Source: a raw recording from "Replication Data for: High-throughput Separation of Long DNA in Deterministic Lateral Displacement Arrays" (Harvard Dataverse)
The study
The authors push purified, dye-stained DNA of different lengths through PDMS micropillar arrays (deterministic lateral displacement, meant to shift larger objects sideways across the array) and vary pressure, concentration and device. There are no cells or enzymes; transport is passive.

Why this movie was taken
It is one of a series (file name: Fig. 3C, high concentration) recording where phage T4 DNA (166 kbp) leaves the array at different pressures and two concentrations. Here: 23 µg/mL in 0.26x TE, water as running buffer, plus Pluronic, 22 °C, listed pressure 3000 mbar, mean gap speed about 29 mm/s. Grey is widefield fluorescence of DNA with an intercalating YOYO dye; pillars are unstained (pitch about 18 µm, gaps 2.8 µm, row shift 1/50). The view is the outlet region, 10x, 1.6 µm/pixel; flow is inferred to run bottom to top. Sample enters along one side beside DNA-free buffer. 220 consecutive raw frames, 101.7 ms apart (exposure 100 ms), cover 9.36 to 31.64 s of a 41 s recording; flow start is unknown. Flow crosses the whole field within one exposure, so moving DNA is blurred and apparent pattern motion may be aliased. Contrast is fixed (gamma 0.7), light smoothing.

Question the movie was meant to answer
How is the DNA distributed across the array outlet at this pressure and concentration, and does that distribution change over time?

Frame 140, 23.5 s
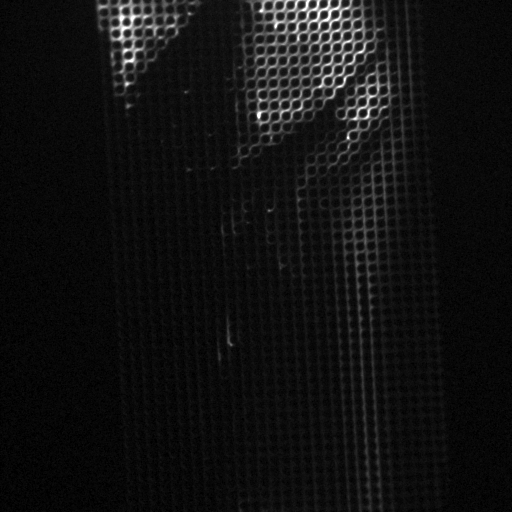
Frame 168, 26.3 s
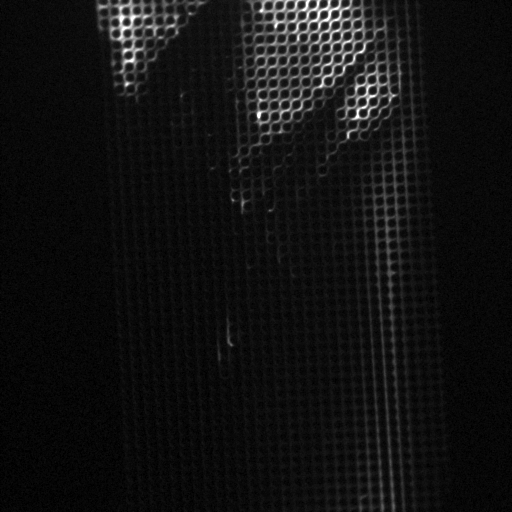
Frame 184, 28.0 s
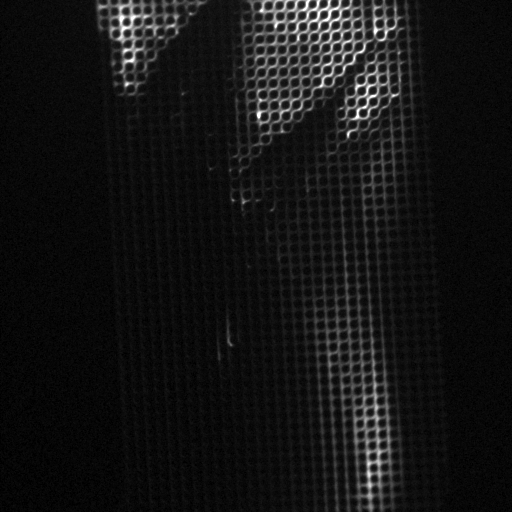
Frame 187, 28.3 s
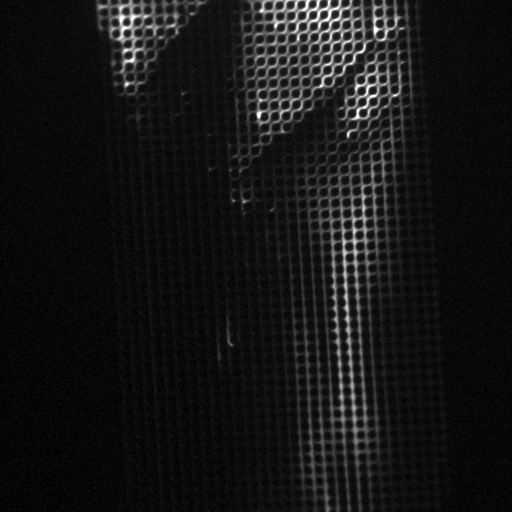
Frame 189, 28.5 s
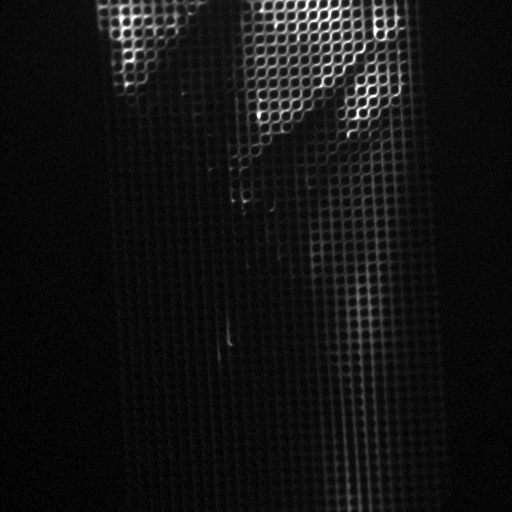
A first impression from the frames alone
The stream's sideways position seems locked to the wave cycle: it jumps toward the middle behind each front, then drifts outward and empties. Seen: the sway looks like a repeating cycle rather than random movement. A wave enters in outer lanes (27.8-28.0 s), bright lanes then lie two or three columns nearer the middle (28.3-28.4 s), and as they dim they move outward and nearly empty (28.5-29.0 s). The order repeats with 29.7-30.3 s (outer), 30.9 s (inner, bright) and 31.3-31.6 s (outward, fading), and roughly with 22.1-23.5 s and 23.9-26.3 s. The notes report the sway and the waves but not a fixed phase between them. Inference: an elastic state that builds, pushes DNA inward, breaks and relaxes would give such a cycle, and so would a swinging inlet stream. Simple size-based bumping predicts a steady position.

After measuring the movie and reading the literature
DNA stream sways field-wide while bright waves crawl
In one recording of crowded long DNA rushing between tiny pillars, the stream's sideways position changed along the whole view within about a tenth of a second in 13 of 14 bright waves, while the waves themselves crawled through several times more slowly, so the sway is only loosely tied to each wave.

Cause is untested: there is no inlet view, velocity field or second wave-bearing movie. What follows rests on 14 fronts in one recording.

Crowded T4 DNA forced through a pillar array does not flow steadily: bright waves pass along the stream while it sways sideways. The first reader proposed that the sway has a fixed place in each wave cycle, inward behind the front, then outward and emptying.

The named episodes are real. At the most upstream rows the mean position moves 2.7 lanes inward between frames 182 and 187, then 4.2 lanes outward by frame 192 as brightness collapses. There, position is further inward just after a front in 12 of 14, by 0.48 lane on average (p=0.02, uncorrected). The effect is weak early (0.20 lane) and stronger in the half the reader watched (0.86), and the cycle is irregular.

But the sway is not carried by the front. The front takes about 4.6 frames to cross 416 um, 0.9 mm/s; the shift takes 0.67 frame, about 6 mm/s. A synthetic stream whose shift travels with the front returned 4.8 frames. Front by front, position lag stays within two frames in 13 of 14 and brightness lags more in 13 of 14; removing diffuse glow gives 14 and 13. The exceptions are the frame-20 front, and frame 62 after glow removal. The centroid has no significant phase to the local front downstream, yet does when aligned to the upstream front, though only 9 of 14 at the lowest rows, where peak-lane fails. This meets half of the reader's refutation condition; a link to front entry survives.

My reading, inferred: position is set upstream and carried at roughly flow speed, while the front is a slow modulation of DNA held among pillars. A swinging inlet remains a live origin, and the source caption describes a pulsing inlet stream. Tilted fronts lighting lanes in turn may contribute at upstream rows.

Could processing produce it? Each exposure spans the frame interval, so the 0.67-frame lag is interpolated and blurred, and C averages lanes without showing DNA crossing. Fixed contrast and smoothing cannot create different lags for T and C; the excerpt limits the count.

None of four other movies has comparable fronts; at 500 mbar brightness and position share one lag. The nearest opened paper, PMC10893274, describes waves with synchronised left-right switching. What remains is the speed difference and phase in a side-fed stream, not found in passages I read; the original wave paper was not located.

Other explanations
1. Swinging or pulsing inlet stream (about 50% as origin of the shift; compatible with the best reading). FOR: source caption 4B describes a pulsing stream at the inlet; C is near-simultaneous across rows. AGAINST: does not by itself explain a front several times slower than the shift. Test needed: inlet imaging; cannot be run.
2. Shift carried by the front at each row, as an elastic push that breaks and relaxes locally (about 10%). FOR: 12/14 fronts and loop sign at upstream rows. AGAINST: C lag 0.67 against 4.79 expected, 13/14 fronts, no local centroid phase at rows 220-340.
3. Oblique front lighting lanes in turn without DNA moving sideways (about 25% as contributor). FOR: at rows 480-510 outer lanes lead lane 7 by 0.2-1.2 frames, inner lanes lag 0.2-3 (r 0.2-0.8); tilted waves are published. AGAINST: order vanishes at rows 220-250; does not explain C moving together at all rows.
4. Artefact: shared glow, baseline, patches, drift, aliasing (about 5%). Diffuse-glow removal and bright-frame restriction leave the result; fronts are continuous ridges over several frames.
5. Steady size-based bumping: rejected; C moves several lanes in a few frames.

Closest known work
Nearest: PMC10893274 (opened): waves in quadratic arrays, cyclic shedding at pillars, flow switching left and right in synchrony across the device. Same: lateral switching together with concentration waves. Left as new: in a side-fed stream, position shifts faster than the brightness front travels (13/14 fronts, one movie).
PMC9611613 (opened): same data; undulating position and concentration waves; no phase or speeds in the passages read.
PMC10603618 (opened in passages): tilted concentration waves of lambda DNA, about 1 Hz for one flow direction, DNA accumulation and vortex loss at each wave, mixing of two side-by-side streams; triangular pillars, no position-versus-brightness lag in the passages read.
PMC6368571 (abstract only): elastic Alfven waves between two obstacles; a possible analogue, not tested.
The original wave paper (ref. 11 of PMC10893274) was not found in my search and not read; it may already give wave speeds.

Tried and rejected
Strict periodic cycle: autocorrelation 0.22, interval CV 0.30. Shift travelling with the front: rejected by lag, synthetic control and front-by-front count. Diffuse glow as cause of simultaneity: rejected, C lag 0.75 after removal. Wake-only front with a steady in-gap stream: rejected, both follow the same row lag; inter-row fraction and inter-row centroid gave no coherent end-to-end lag. Loop test at rows 220-385: not significant. Other movies: no fronts, and at 500 mbar brightness and position share one lag.

